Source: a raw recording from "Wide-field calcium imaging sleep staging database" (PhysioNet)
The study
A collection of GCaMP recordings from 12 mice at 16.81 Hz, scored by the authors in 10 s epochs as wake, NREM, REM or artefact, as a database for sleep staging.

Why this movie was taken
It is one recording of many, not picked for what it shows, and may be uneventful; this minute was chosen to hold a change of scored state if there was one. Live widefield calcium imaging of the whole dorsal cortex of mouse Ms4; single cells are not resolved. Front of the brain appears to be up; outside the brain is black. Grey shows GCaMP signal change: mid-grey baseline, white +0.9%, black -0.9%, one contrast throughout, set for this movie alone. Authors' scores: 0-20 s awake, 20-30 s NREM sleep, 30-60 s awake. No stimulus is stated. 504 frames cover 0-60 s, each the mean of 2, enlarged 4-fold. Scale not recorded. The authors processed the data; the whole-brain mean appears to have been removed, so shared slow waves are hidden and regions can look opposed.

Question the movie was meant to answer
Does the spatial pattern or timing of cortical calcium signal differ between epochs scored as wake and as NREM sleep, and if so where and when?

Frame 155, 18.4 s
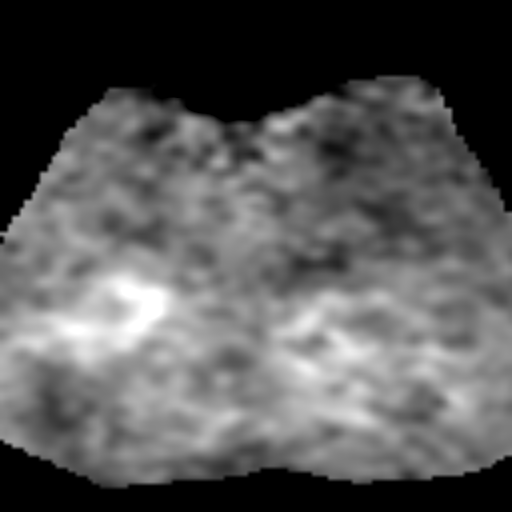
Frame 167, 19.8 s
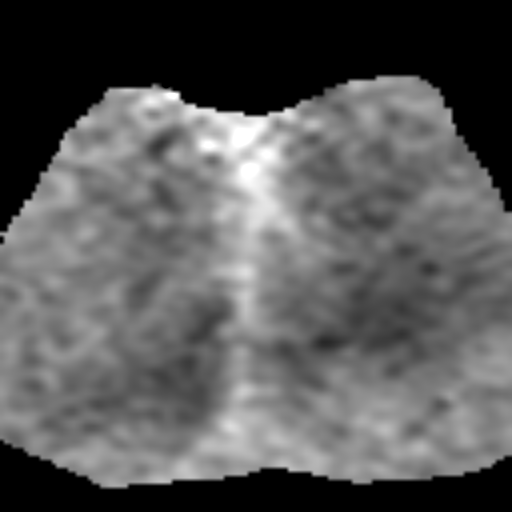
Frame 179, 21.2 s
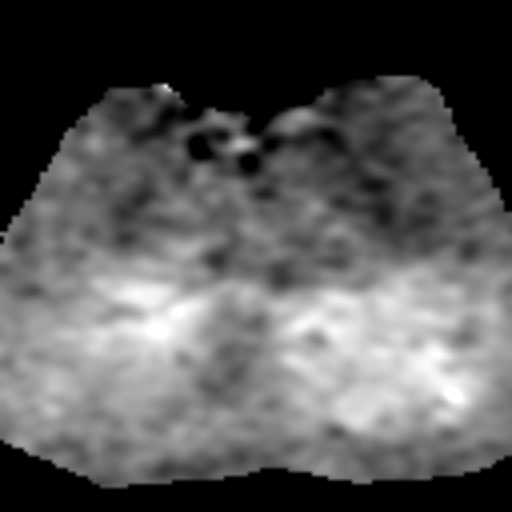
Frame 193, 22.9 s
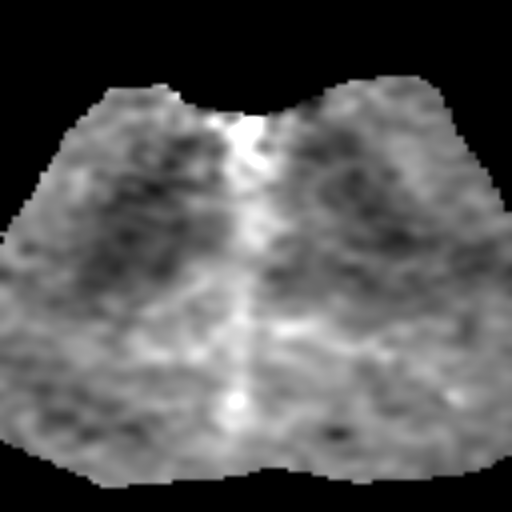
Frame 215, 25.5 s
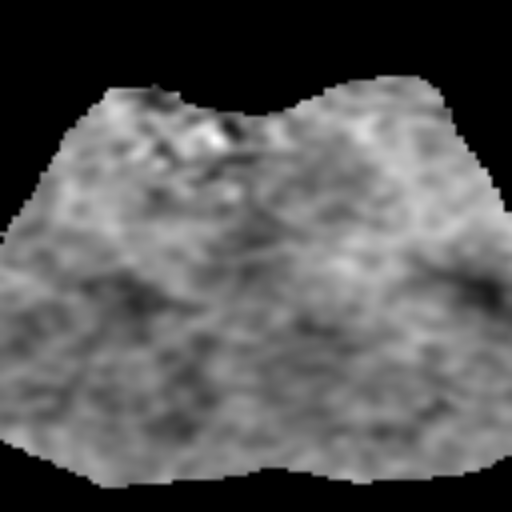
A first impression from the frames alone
The neuron-poor midline may act as an inverted readout of the removed whole-brain signal. Seen: the strip is bright at 19.3-20.0 s, weak at 20.3 s, bright at 20.5 s and gone by 20.8 s; it peaks after the parietal bursts (22.9 and 33.4 s), but is spottily dark from 26.0 s through the paired parietal burst at 27.3 s, and dark spots at 37.2-37.5 s vanish by 37.8 s. Established: subtracting a mean makes tissue that lacks the shared signal change with opposite sign. Inference: dark during and bright after a burst is what a hidden shared rise and then fall would give. Delayed blood explains the late bright phase well but explains less well the dark phase before a burst or the sub-second flicker. If right, hidden slow waves could be partly estimated from this strip.

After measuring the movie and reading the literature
Midline strip brightens about 1.4 s after bursts
In three of six recordings, all from one mouse, the strip over the brain's main midline vein brightens about 1.4 seconds after activity in the rear cortex; blood is a likelier but untested cause than a hidden readout of whole-brain activity, and its opposition to the rest of the cortex does not show which is right.

The decisive test, comparing the strip with the unregressed whole-brain mean and reflectance, could not be run. The cause stays inferred.

The superior sagittal sinus is a large midline vein that drains the cortex. The first reader saw the strip above it brighten after bursts in parietal cortex and sometimes darken, and proposed that it gives an inverted readout of the whole-brain signal removed in processing.

The strip is real. It varies about four times as much as sham strips, and its front and rear halves rise and fall together while sham halves do not [18]. The listed moments hold. It is clearly bright after three of four bursts checked, but clearly dark during only one, where darkness began before the burst [12, 18].

The strongest timing result is a delay: parietal cortex is followed by the strip after 1.3 s (r 0.60, against -0.04 at zero lag) [15]. It appears in three of six movies, all from one mouse, each beyond phase-randomised chance [38]. It is absent in a fourth movie of that mouse and in one movie from each of two other mice [15]. A filter fitted on the two other positive movies predicts this one at r 0.73, but underpredicts the 26-27 s dark phase and the bright peaks, and fails or is weak in the three negative movies [18]. Delayed blood, or calcium data imperfectly corrected for it, fits best but only in part.

The strip also opposes the cortical interior at zero lag above 1 Hz in five of six movies [23]. Sham strips do not; they correlate positively with the rest [28]. Yet with the mean removed, signal shared by the strip and about a third of the mask must be balanced elsewhere, and a simulated strip with a private vascular signal opposes the interior as fully as one lacking the shared signal [36]. The processing can therefore make the opposition, and it cannot identify inversion.

How the mean was removed matters. After plain subtraction a low-gain strip copies the hidden signal upside down (r -1.00); after per-pixel regression it does not (-0.01) [36]. This laboratory's toolbox regresses [37]; that the database did is inferred. At 0.1-0.3 Hz, where the two are most coherent here, the phase is not clean antiphase [28]. In favour of the readout, one event in Ms4_fc5 shows the strip darkening as somatomotor cortex brightens [24].

Some sub-second flicker lasts one frame [25, 28], faster than GCaMP usually decays; pulse, motion or illumination is likelier than slow waves, untested.

The nearest paper opened already marks the anterior midline under a venous sinus as low-quality signal [32]; others warn of opposition created by regression [33] and suspect the sinus of contaminating fluorescence [31]. I judge a vascular and processing artefact about 65% likely and the readout about 12%.

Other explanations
1. Inverted readout of the removed mean (the finding), about 12% as main source. For: strip is near antiphase with the interior at 0.5-4 Hz (phase 148-178 degrees, coherence 0.26-0.62) [28]; sham strips instead correlate positively with the rest (0.23-0.41), so opposition is not forced on every small patch [28]; at fc5 frames 28-32 somatomotor cortex brightens as strip darkens [24]; in Ms2_fc1 the strip opposes parietal cortex at zero lag (-0.55, limit 0.41) [15]. Against: about 32% of the mask moves with the strip (slope above 0.1) [28], and with zero mean the rest must oppose it. Simulated low-gain and independently vascular strips both give r -1.00 with the interior. The strip tracks the hidden mean after plain subtraction (-1.00), not after per-pixel regression (-0.01) [36]; this lab's toolbox regresses [37]. At 0.1-0.3 Hz, where coherence is highest in main (0.73-0.79), phase is -120 to -143 degrees, not clean antiphase [28]. Ms2_fc1 interior is +0.18 with the strip, and lateral rim does not follow the strip in Ms4 [23].
2. Pulsation, motion or illumination noise for the sub-second flicker, about 60% for that component alone. For: one-frame spike in strip-interior correlation (-0.56 between -0.48 and -0.40) [28]; frame 28 of main appears and vanishes in one frame (119 ms) [25], faster than GCaMP usually decays (established knowledge). Against: not measured; fc5 frames 28-32 last longer [24].
3. Midline cortical activity, about 5%. For: such cortex lies under the strip. Against: narrow, continuous front to back, delayed.
4. Display, splice or random noise, under 2%: rejected by sham strips and absence of duplicate frames [9, 18].

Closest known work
Nearest: PMC8920489 (opened), mouse optical intrinsic imaging. Same: global signal regressed from all pixels; the anterior midline 'underneath a venous sinus', like the mask border, has lower signal quality and longer autocorrelation. Differs: haemoglobin, not calcium. Left as new: only a 1.3-1.4 s strip delay after parietal activity in one mouse, which ordinary blood delay would explain.
PMC9976616 (opened): widefield toolbox from the Culver lab. Same: global mean regressed out. Differs: no midline result in the passages read.
PMC5489207 (opened). Same: regression mandates values averaging to zero and can create opposed regions. Differs: human fMRI, no sinus.
PMC12119086 (opened). Same: blood alters apparent fluorescence, and the superior sagittal sinus is suspected of contributing more strongly in ACC. Differs: GFP, mainly two-photon, no mean removal.
PMC5726755 (opened). Same: global regression in mouse imaging. Differs: stroke haemodynamics.
PMC10152182 (opened): widefield haemodynamics review; no match in the passages read.

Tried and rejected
Not testable: raw global mean, reflectance, motion, pulse. Noise or duplicate frames: rejected [9, 18]. Lateral rim as a second signal-poor readout: does not follow the strip in Ms4 (r -0.04 to 0.38 overall, -0.09 to 0.12 above 1 Hz) [23]. Zero-lag opposition as proof of inversion: uninformative after simulation [36]. Borders as a second readout: front and rear borders share the strip's sign by eye in most maps, but in Ms4_fc1 the rear edge goes the other way; not quantified [23]. Shape of the opposing interior map: repeatable (half-to-half r 0.70) and not uniform, but regression weights or light scatter could give that (inference) [28]. Sleep score: strip mean 0.05% in the NREM epoch, 0.07% either side; SD 0.22% there, 0.10-0.19% elsewhere, one epoch only [38]. Later delay in the rear half (1.67-1.90 s against 1.19-1.43 s) in three Ms4 movies [38]: rear flanks overlap the parietal region, so not claimed.
Processing checks: averaging two frames (119 ms) is too short to make a 1.3 s delay (inference); flank subtraction did not make it, since the raw strip gives r 0.60 at 1.43 s [15]; clipping is under 1% of pixels [1]. Mean removal can make the opposition [36]. A one-minute excerpt need not keep regression's exact zero correlation (inference).

